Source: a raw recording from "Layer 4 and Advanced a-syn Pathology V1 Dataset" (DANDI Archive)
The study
Alpha-synuclein preformed fibrils, which seed Lewy-like aggregates, were injected into mouse primary visual cortex (V1), and neuronal calcium was imaged there in vivo to follow activity in layer 4 (3-6 months after injection) and at an advanced stage of pathology (another mouse line, 11-13 months).

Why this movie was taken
It is one recording of many, not chosen for what it shows, and may be uneventful. It is a visual stimulation run (labelled DG, read as drifting gratings) in live Scnn1a-Cre:GCaMP8s mouse 1087, 3 months after injection; whether it received fibrils or was a control is not stated. Two-photon imaging of GCaMP8s, targeted mainly to layer 4 excitatory neurons; it brightens when they fire and does not label aggregates. Left: fluorescence. Right: same field, dF/F above each pixel's 30th percentile in this clip, 0% (black) to +75% (white); speckle is noise, embossed edges are motion. Clip of 59.6 s, 150 frames about 0.4 s apart, each averaging 4 raw frames (10 Hz), so faster events are blurred. Frames rigidly aligned and smoothed; bleaching not corrected. Stimulus times not stored; scale not recorded; the picture may be rotated or mirrored.

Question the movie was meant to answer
Which cells, if any, change in calcium signal during the visual stimulation run, when, and how are any changes distributed over the field and time?

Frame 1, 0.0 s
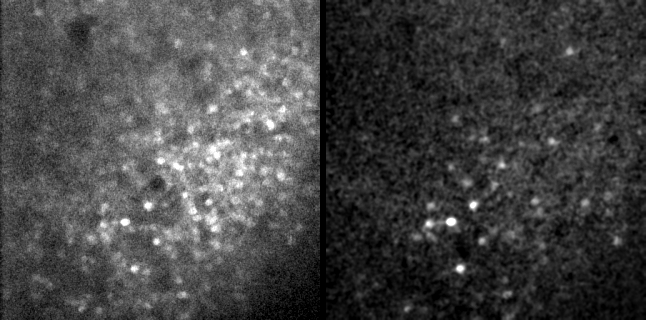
These are excitatory neurons of mouse primary visual cortex, mainly in layer 4, the main target of visual input from the thalamus. When such a neuron spikes, calcium enters through voltage-gated channels and binds GCaMP8s, which brightens and then dims as calcium is pumped out, so each cell's brightness follows its recent firing. Gratings normally recruit only the cells whose preferred orientation and receptive field match the stimulus. The run asks which cells respond and when, in a cortex where alpha-synuclein seeding may or may not have disturbed firing; this animal's treatment is not stated.

The labelled cell bodies crowd into an oblique band, probably where the imaging plane best crosses the expressing layer, and the round dark gaps are probably blood vessels in cross-section. Activity is already sparse and uneven. Three cells near the band's edge stand far above their own baseline, a neighbour of the strongest is also raised, and perhaps a dozen scattered cells are weakly elevated. Most labelled neurons, including many bright ones, show little dF/F, so their brightness probably reflects resting calcium or indicator level rather than current firing. Without stimulus times, this early activity could be grating-driven or spontaneous.

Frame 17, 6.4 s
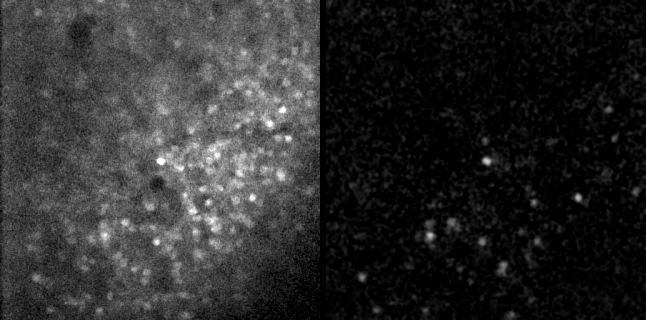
Firing passes between small, overlapping sets of neurons rather than recruiting the whole layer, and several members hold it for seconds. Of the three initially strong cells, one fades within about 2.5 s, one dims more gradually to about half by 4.8 s, and the strongest stays raised through 5.6 s with two close neighbours also near the top of the scale. A cell above the vessel peaks at 1.2 s but stays elevated to 5.6 s. On the band's far side another neuron builds from 0.8 s, is at the top of the scale by 2.0 s and holds it to 5.2 s, followed by an in-band cell from 2.4 s and two far-end cells around 3.2 s. A small cluster near the central vessel is clearest at 4.4 s.

GCaMP8s typically decays in under a second after brief firing, so signals lasting 2–3 s or more probably reflect repeated spiking. Staggered onsets could come from different preferred stimuli or from spontaneous activity.

At 6.4 s the whole field dims by about 12%, by a similar fraction in quiet cell bodies, neuropil and vessel gaps, without losing sharpness. A proportional drop rules out added screen light as its main cause; reduced excitation or collection, or calcium falling throughout the tissue, would fit. The cell beside the vessel still stands out.

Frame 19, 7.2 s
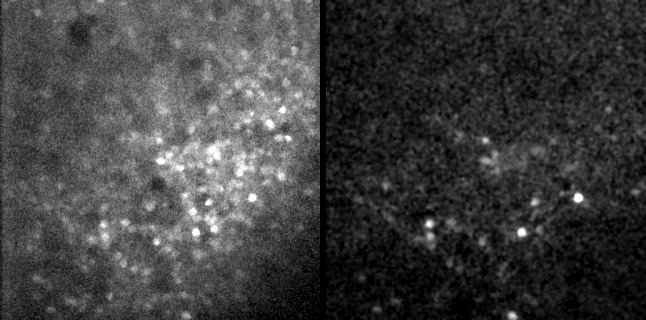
One long-active neuron re-emerges from the lull and a second joins it. The cell on the band's outer edge, at the top of the scale from 2.0 to 5.2 s, dimmed with the whole field at 6.4 s and is back at the top by 6.8 s, so its firing probably continued throughout. A second cell further along the band, near baseline at 6.4 s, climbs over two successive frames to similar strength, a true new onset, probably through a burst of spikes. In a close pair on the band's other side, the upper cell strengthens threefold while its neighbour holds level, so adjacent neurons are firing independently. The persistent cell beside the vessel declines even as the background rises, so its fall is probably a real drop in firing.

Diffuse signal recovers across the field, with a faint extra patch in the band near the vessel. The patch suggests local neuropil or out-of-focus cells becoming active. The broader recovery could be shared calcium or a change in excitation or collection, and grating timing is unknown.

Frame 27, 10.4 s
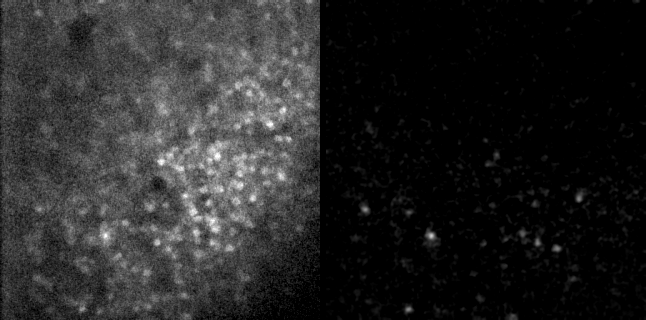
Activity keeps rotating among a few neurons, and the pair beyond the band swaps roles. Its lower cell strengthens as the upper one fades, dominates by 8.4 s and holds the top of the scale to 10.0 s, probably through repeated spiking. The two leading cells of 7.2 s decline: the one further along the band loses about a third by 8.4 s, while the outer-edge cell dims more gradually. The patch near the vessel is gone by 8.4 s, so it was a transient.

Other neurons take turns: one below the pair from 8.0 to 10.0 s, one high in the band at 8.4–8.8 s, one outside the band at 8.8–9.6 s, and two far from the band, near the field's margins, that fire strongly from 9.2–9.6 to 10.0 s. A band cell firing at 9.6–10.0 s had also fired at 1.6–2.0 and 5.2–5.6 s. A return roughly every 4 s could be a response to a repeated stimulus, though three bursts cannot show it.

Diffuse signal falls abruptly at 10.4 s, by a similar fraction in the band and the sparse tissue and without blurring. Simultaneous dimming of cells therefore overstates their loss of firing.

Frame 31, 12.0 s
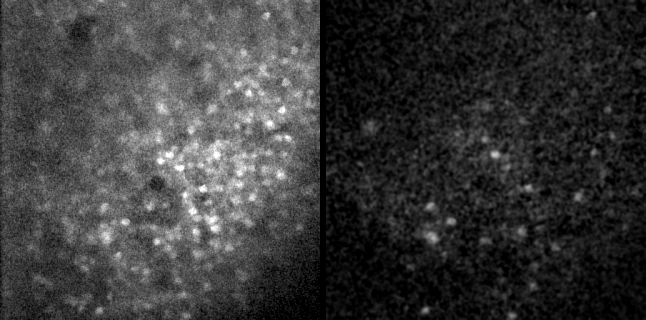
The layer comes out of a field-wide lull with a mix of returning and newly active neurons. Through 10.8 and 11.2 s nearly every dF/F signal sinks, but the lower cell of the pair beyond the band and the persistent outer-edge cell stay faintly visible and brighten again by 11.6 s. Their firing probably outlasted the dip, which looks largely like a shared change rather than silence.

As the background recovers, a weak cell inside the band beyond the vessel rises at 11.6 s and strengthens by 12.0 s. Another, at the band's tip above the vessel, is the clearest new onset, standing out sharply at 12.0 s. Two cells near the pair's lower cell also brighten in that frame, but neither is new: one was the strongest neuron of the first 5 s, and the other fired near 2–3 s. Re-engagement of the same neighbours could reflect shared input, whether grating-driven or spontaneous.

The background rises in proportion across densely and sparsely labelled tissue, and the tissue shows no measurable jump or blur at 12.0 s. Weak onsets could still be part of that shared rise until they persist.

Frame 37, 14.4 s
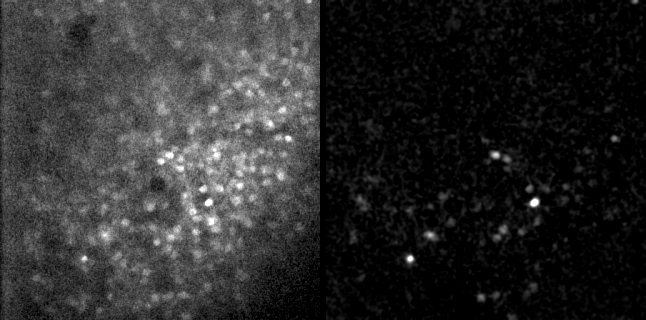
A local group of neurons fires together, then two widely separated cells take over in step. The cell at the band's tip above the vessel, first seen at 12.0 s, peaks from 12.4 to 13.2 s with three close neighbours weakly to strongly active, the adjacent one most clearly at 12.8 s. They fade at different rates, while the tip cell is still raised at 14.4 s, so its firing was real and probably repeated. The trio beyond the band also persists to about 13.2 s, supporting those responses.

A cell inside the band beside a small dark gap, the one active from about 2.4 s, and another well outside the band then rise together: both are near baseline at 12.8 s, about half-scale at 13.2 s and at the top of the scale by 14.0 s. The matched climbs suggest shared drive, from a grating or a spontaneous event. Both stay bright as diffuse signal collapses at 14.4 s, so they are strongly firing.

That drop follows those at 6.4 and 10.4 s, about 4 s apart. Such spacing hints at a cycle, but three drops cannot establish it, and a proportional dimming of the whole field need not be a stimulus response.

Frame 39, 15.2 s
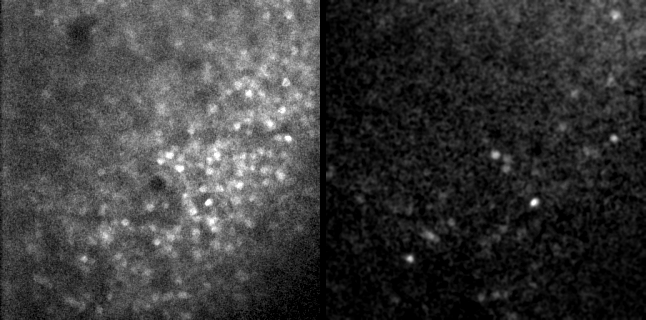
The two neurons that took over by 14.0 s now separate. The cell inside the band stays near the top of the scale through the lull at 14.8 s and is still strong at 15.2 s, so it is probably still spiking. The cell outside the band dims with the lull and regains only part of its brightness as the background recovers by 15.2 s, so its firing has probably eased without stopping. Several faint cells around the in-band neuron also fade against that rising background. The tip cell above the vessel remains moderately raised, and one of its neighbours becomes slightly clearer.

Activity may be shifting toward the band's far end. A cell on its far side regains strength after dimming at 14.8 s, another brightens strongly beyond it, and a few weaker ones emerge. Diffuse signal rises most there too, which could be local neuropil drive, but a tilt would also lift that region. These single-frame onsets need to persist before they count as recruitment.

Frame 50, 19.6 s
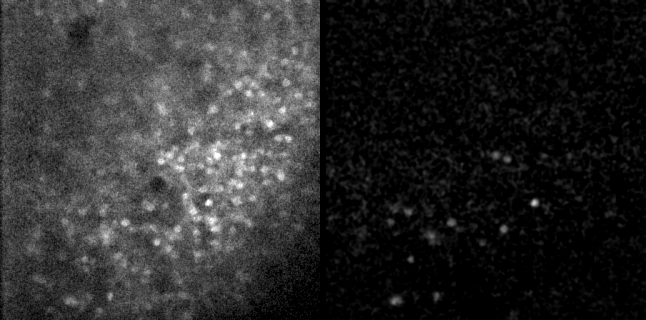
Firing concentrates at the end of the band beyond the vessel, opposite the far end, so the shift suggested at 15.2 s lasts only about 2 s. The far-end cell that brightened then peaks at 15.6 s and is weak by 17.6 s, while another wavers throughout. Beyond the vessel, two neighbouring neurons peak together at 16.8 s, then separate: one falls by half by 17.6 s, while the other is strong again at 18.0 s, when a third cell nearby brightens. Partly shared input with different tuning could explain this, as could spontaneous local activity.

The in-band neuron stays near the top of the scale through 19.2 s, about 5 s in all. Sustained spiking is likely, since indicator decay alone is too fast.

Diffuse signal, including a brief patch in the band at 18.8 s, falls back to its baseline at 19.6 s, roughly 5 s after the last drop began, weakening a strict 4 s cycle. Two cells well outside the band stand out despite this, so they are probably newly firing.

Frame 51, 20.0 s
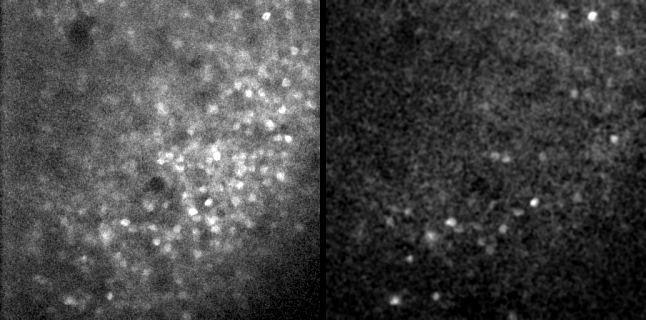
Several new neurons join at the band's far end as the lull lifts, while activity at the other end continues. A cell beyond the far end goes from indistinguishable to the top of the dF/F scale within one 0.4 s frame. Another on the band's outer margin becomes strong, and a third between them rises weakly. The two stronger cells far exceed the background recovery, so they are probably firing bursts; the weak one needs to persist.

The in-band neuron beside the small dark gap stays bright through both frames, so its activity outlasts the dip. Toward the vessel end, one cell strengthens, while the other band cells gain little beyond the shared recovery and show no clear change of their own. The two cells newly noted outside the band strengthen, supporting their onset.

Diffuse signal recovers within one frame, by a similar fraction in dense and sparse areas and with no change in sharpness. It is therefore a shared scaling rather than a focus change, and the mixed single-cell changes stand out from it; they could be grating-driven or spontaneous.

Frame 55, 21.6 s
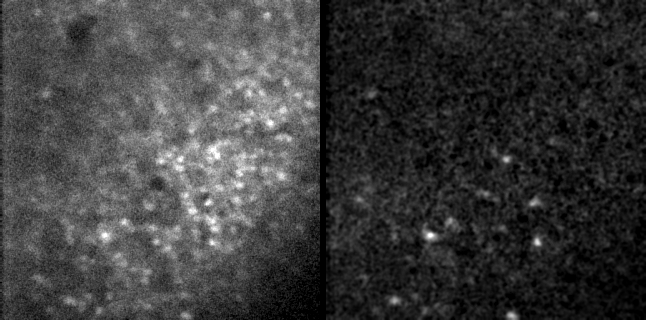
Firing leaves the band's far end and concentrates nearer the vessel. The outer-margin cell weakens steadily from 20.0 to 21.2 s, so its burst is probably ending. The weak cell between the two far-end cells never becomes strong, and a neighbour at the margin flares only briefly at 20.4 s. The cell beyond the far end holds the top of the scale through 20.8 s and starts down at 21.2 s, probably after repeated spiking. In a close pair beside the vessel, one neuron climbs to the top of the scale by 21.2 s while its partner changes little, again showing cell-specific firing. The in-band neuron dips at 20.8 s and rebounds, suggesting a second burst.

At 21.6 s the image blurs for that frame, so the near-loss of the far cell and the softening of band cells are partly movement. Two of the cells that now lead, one in the pair beyond the band and one at the lower band margin, were already rising at 21.2 s, before the blur, so they probably began firing. The band cell is the one that fired near 2, 5.5 and 10 s.

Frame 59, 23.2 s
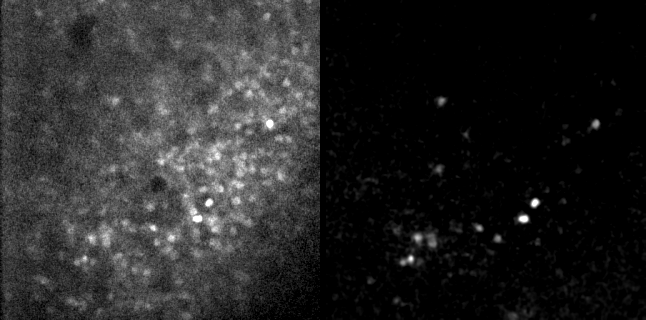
Nine neurons scattered through the layer switch on together, the broadest single-frame recruitment so far. The in-band cell beside the small dark gap leads, strengthening at 22.0 s. By 22.4 s, a single frame later, it is at the top of the scale with the cell just below it and one at the band's far end, while other cells switch on toward the vessel end and outside the band. Such near-synchrony suggests shared drive, from a grating or a spontaneous event such as a change in brain state.

Most stay visible as diffuse signal sinks from 22.8 s and collapses at 23.2 s, so a light offset cannot explain them. The tissue is sharp again after the blur at 21.6 s, and its quiet structure does not change at 22.4 s, so cells entering focus are an unlikely explanation. The two in-band cells stay near the top, probably still spiking, while the far-end cell fades. The two cells that led at 21.6 s stay strong at 22.0 s and fade from 22.4 s, as expected of bursts ending.

This drop comes 3.6 s after the last, but earlier gaps were longer, so a rhythm is unproven.

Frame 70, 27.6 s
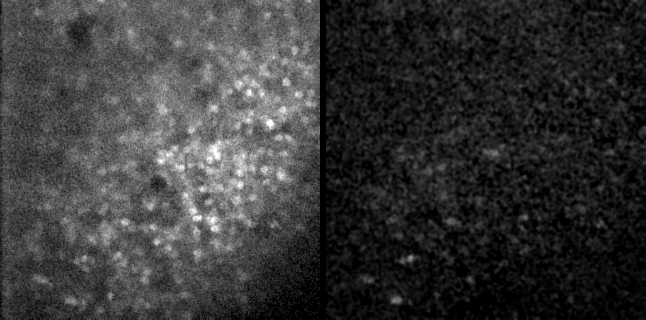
The broad burst of 22.4 s winds down, and firing becomes sparse again, mainly beyond the vessel. The two leading in-band neurons dim together through 24.8 s and are weak by 25.6 s, falling even as the background recovers at 24.8 s. Their spiking has therefore probably eased over a couple of seconds, and the shared time course is consistent with shared drive ending. The far-end cell also fades.

In a close pair beyond the vessel, the stronger neuron nearly disappears by 24.8 s while its partner stays faintly raised. The stronger neuron then returns to the top of the scale by 25.6 s, probably through a second burst. Another cell toward the field's edge is active from 25.6 to 26.0 s, and one below the in-band pair flares briefly at 26.0 s.

Diffuse signal sinks again from 26.4 to 26.8 s, with the bursting neuron still visible. The low point is again 3.6 s after the previous one, but the field had stayed dim for about 2 s from 22.8 s, so the spacing is not a clean cycle. By 27.6 s the background returns but few cells do, so the layer is genuinely quiet.

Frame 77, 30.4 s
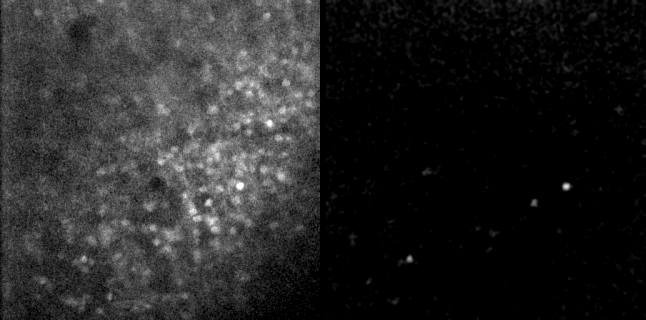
After the brief quiet, the layer recruits another scattered set of neurons, and this time the cells follow different time courses. At 28.8 s a cluster on the vessel side of the band and several band cells rise within one frame, consistent with shared drive. The cluster then fades, while one in-band neuron climbs to the top of the scale by 30.0 s. A second, beside the small dark gap, builds from weak to strong over the same period, and a cell beyond the vessel strengthens from an already raised level. A cell on the vessel's other side peaks near 29.6 s and wanes.

The background falls during these climbs, so they probably reflect continued spiking; the cluster's fading is less certain.

At 30.4 s diffuse signal nearly vanishes, leaving three cells clearly raised, though dimmer. This is the third successive 3.6 s interval between low points, but an extra drop at 29.2 s breaks the pattern and the gaps before 19.6 s were uneven, so chance remains a fair explanation. The tissue stays sharp and dims in proportion, which argues against focus and screen light as the cause.

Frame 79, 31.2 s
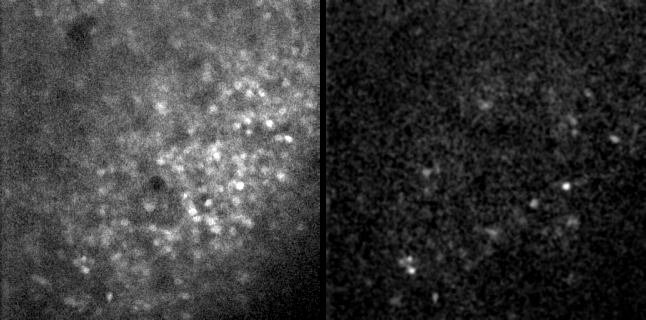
The layer carries its small active set through the lull, and a few more neurons appear as the background lifts. The leading in-band neuron dims at 30.8 s even as diffuse signal starts to return, then regains strength at 31.2 s, while the cell beside the small dark gap stays weakly raised. Both outlast the collapse, so they are probably still spiking.

Beyond the vessel, the previously active neuron weakens at 30.8 s. At 31.2 s its close neighbour goes from baseline to the brightest of a small cluster in one frame, far more than the background gains, so a fresh burst in a local group is likely. A cell further out and another at the band's outer margin also emerge in that single frame; the margin cell had fired near 3–5 s.

Alignment had to correct a small sideways jump at 31.2 s. The quiet tissue hardly changes in sharpness or pattern once corrected, so a plane shift is not evident, but a brief one could still enhance the weaker onsets, which need to persist.

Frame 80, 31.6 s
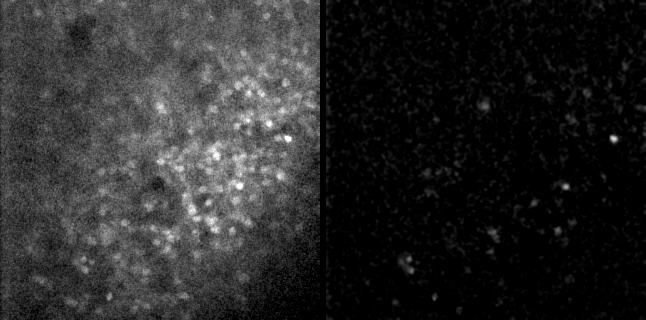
One neuron at the band's outer margin is now firing strongly while almost everything around it dims. It was moderately raised at 31.2 s, and it brightens further as diffuse signal collapses, so its onset was real and has grown into a burst. A smaller cell lower on the same margin also emerges, but it needs to persist.

The leading in-band neuron and the cell beside the small dark gap both weaken but stay visible; part of their dimming is probably the shared drop rather than lost firing. In the cluster beyond the vessel, the neuron that flared at 31.2 s loses more than half of its dF/F, more than the shared drop of about a tenth would cause. The tissue is no less sharp than in the previous frame, so this was probably a brief burst ending rather than a cell leaving focus.

This collapse comes only 1.2 s after the last, which breaks the 3.6 s spacing. With sharpness unchanged, neither a plane change nor a regular stimulus cycle accounts for it well.

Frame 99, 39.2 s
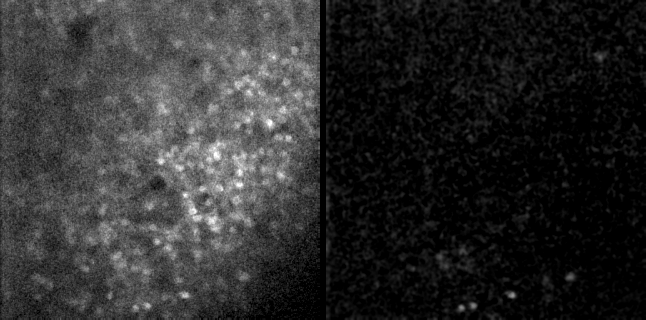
Firing moves away from the dense band to a few neurons near the field's edge beyond the vessel. The outer-margin cell is almost gone by 32.8 s even though the background has risen, so its burst was brief. The leading in-band neuron stays moderately raised through 34.0 s, then fades and does not return; a different band cell close beside it brightens from 36.4 to 37.2 s.

One edge neuron switches on at 33.2 s and stays strong at 34.0 s while diffuse signal is collapsed; its close neighbour follows about 1.6 s later, is strong by 35.2 s, and both remain near the top at 36.8 s, with a weaker cell on either side. Staggered onsets make a simple focus shift unlikely, so this is probably repeated spiking in a local group with partly shared input, grating-driven or spontaneous. The pair dims by 38.0 s and stays weak at 39.2 s despite some background recovery, so its firing has probably eased. A separate cell further along the edge appears at 38.0 s and persists.

Low diffuse signal at 34.0 and 38.0 s could be read as a rhythm, but it is also low at 32.4 and 35.2 s, so a regular stimulus cycle remains unproven.

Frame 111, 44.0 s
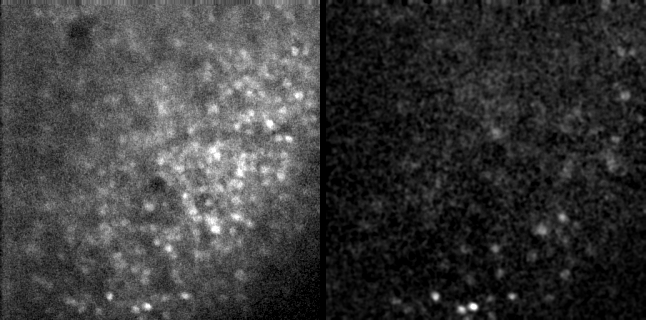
The small group at the field's edge beyond the vessel starts a second, stronger episode of firing, with its cells joining in turn. Diffuse signal is low from 39.6 to 40.4 s and the group nearly vanishes with it. One member of the close pair returns first, by 40.8 s, and its partner climbs from weak at 41.6 s to the top of the scale at 42.4 s, about 1.6 s later, much as in the first episode. The background falls over the same second, so this is probably a real burst. A cell further along the edge peaks at 42.4–42.8 s and then fades against a rising background. A cell on the pair's other side switches on by 42.8 s and stays bright. The repeated order suggests shared input or local excitation, with individual timing.

In the band, one neuron on the inner side stays modestly raised from 41.6 s, and two near its outer margin are clearest by 44.0 s. Faint far-end cells appear as the background lifts; slight movement makes them uncertain. Low diffuse signal at 40.4 and 42.8 s does not fit a 3.6 s rhythm.

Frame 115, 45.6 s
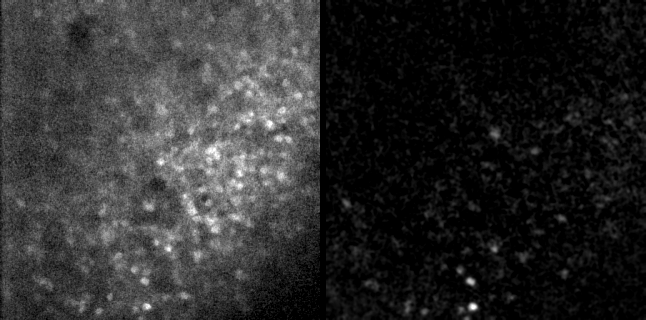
The edge group beyond the vessel breaks up, and its firing narrows to one member of the close pair plus a cell slightly nearer the band. Both pair members dim from 44.4 to 45.2 s. At 45.6 s one returns to the top of the dF/F scale while its partner stays weak, so their spiking has probably separated. The neighbour that joined at 42.8 s fades to near baseline. The cell nearer the band, which also fired near 26 s, rises from 44.4 s, weakens at 45.2 s and strengthens by 45.6 s, when diffuse signal has collapsed, so a brighter background cannot explain its rise.

In the band, the inner-side neuron persists throughout, probably firing modestly, while the two near the outer margin decline. One far-end cell flares at 44.8–45.2 s, and another within the band lingers weakly.

The tissue looks slightly sharper from 44.8 s, so a small plane shift may exaggerate the dip and rebound at the edge.

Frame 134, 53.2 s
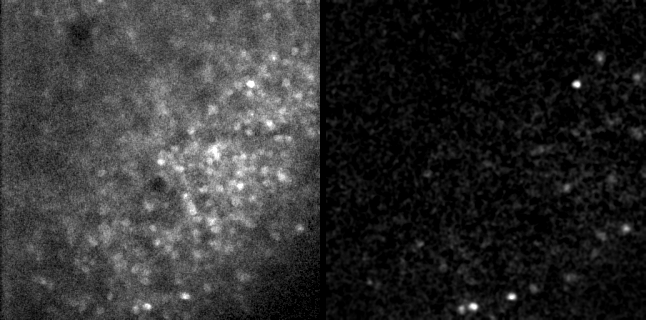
Firing stays in the edge group beyond the vessel and then appears strongly at the opposite, far end of the band, so two distant sites are active together. One member of the close edge pair remains near the top of the scale at 46.8 s while diffuse signal is collapsed. Its partner is visible again by 48.0 s, though weaker, so the separation at 45.6 s was partial. The pair weakens at 49.6 s as the slightly inner cell and a few neighbours rise, then its stronger member recovers by 52.0 s with a third edge cell. These alternating turns suggest partly shared input with individual timing.

The upper cell of the pair beyond the band, strongly active in the first 5 s, flares in a single frame at 46.8 s and is weak by 48.0 s, fitting a brief burst.

One far-end neuron emerges faintly at 50.8 s against low background, jumps to the top of the scale at 51.2 s and holds it through 53.2 s, probably through repeated spiking. A neighbour beyond it brightens most at 52.8 s; a new outer-side cell at 52.8–53.2 s still needs to persist. Grating-driven and spontaneous recruitment remain indistinguishable.

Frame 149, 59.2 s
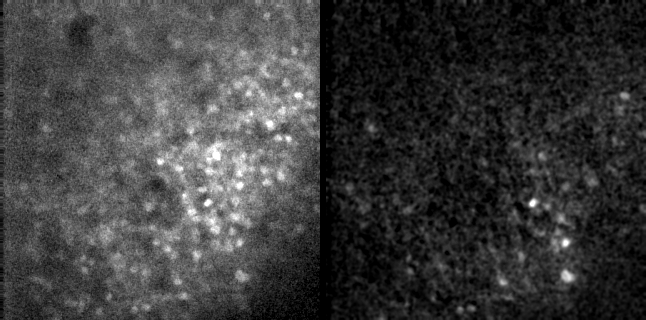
Firing leaves both the edge group and the far end and moves to the lower stretch of the band's outer margin, between the vessel and the edge. The far-end neuron drops almost to baseline as diffuse signal collapses at 54.4 s and returns only weakly, so its burst has probably ended; the outer-side cell seen at 53.2 s does not persist. The edge pair outlasts the collapse and fades only by 57.2 s.

At 56.0 s two adjacent margin neurons are firing together, as is the cell further up the margin that burst at 31.6 s. The margin pair outlasts a dip in the background at 56.4 s and is strong at 57.2 s, so shared input and repeated spiking are likely. A cell closer to the edge strengthens more gradually and is bright by 59.2 s.

Blurring at 58.4 s, then sharper cells and a blank alignment strip at 59.2 s, indicate movement, so the pair's dimming and its lower member's rebound may partly reflect focus. The in-band neuron beside the small dark gap goes from baseline to near the top of the scale at 59.2 s. It also brightens in raw fluorescence, and it has fired repeatedly before, so renewed firing is likely. No link to the gratings is proven.

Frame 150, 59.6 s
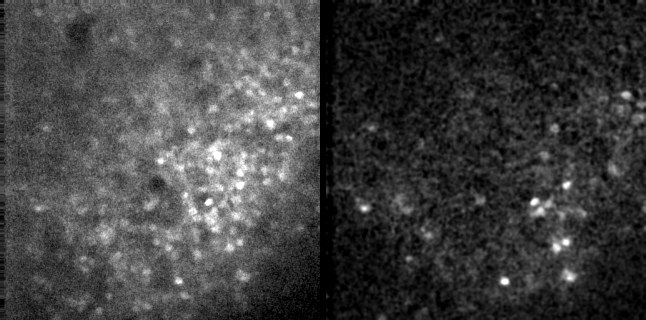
Several scattered neurons switch on almost together in the last frame, leaving about fourteen cells standing out, as many as in any earlier frame. Outside the band, toward the edge beyond the vessel, one cell climbs from moderate to the top of the dF/F scale. It also brightens in raw fluorescence, making a fresh burst the likeliest explanation. Beside the bright lower member of the margin pair, a different neighbour switches on, while the pair's upper member stays weak, so the old pair has separated.

The in-band neuron stays bright as close neighbours emerge, consistent with local shared input, and the band cell that led near 30 s brightens sharply. A cell far outside the band that fired near 9–10 s returns, a few cells at the far end rise, and the one closer to the edge stays bright.

The field shifts sideways a little further, but it is as sharp as at 59.2 s, so a focus change between these frames is unlikely. Near-synchronous recruitment with movement could reflect a change in brain state or shared visual drive. The clip ends before these onsets can prove lasting or be tied to a grating.

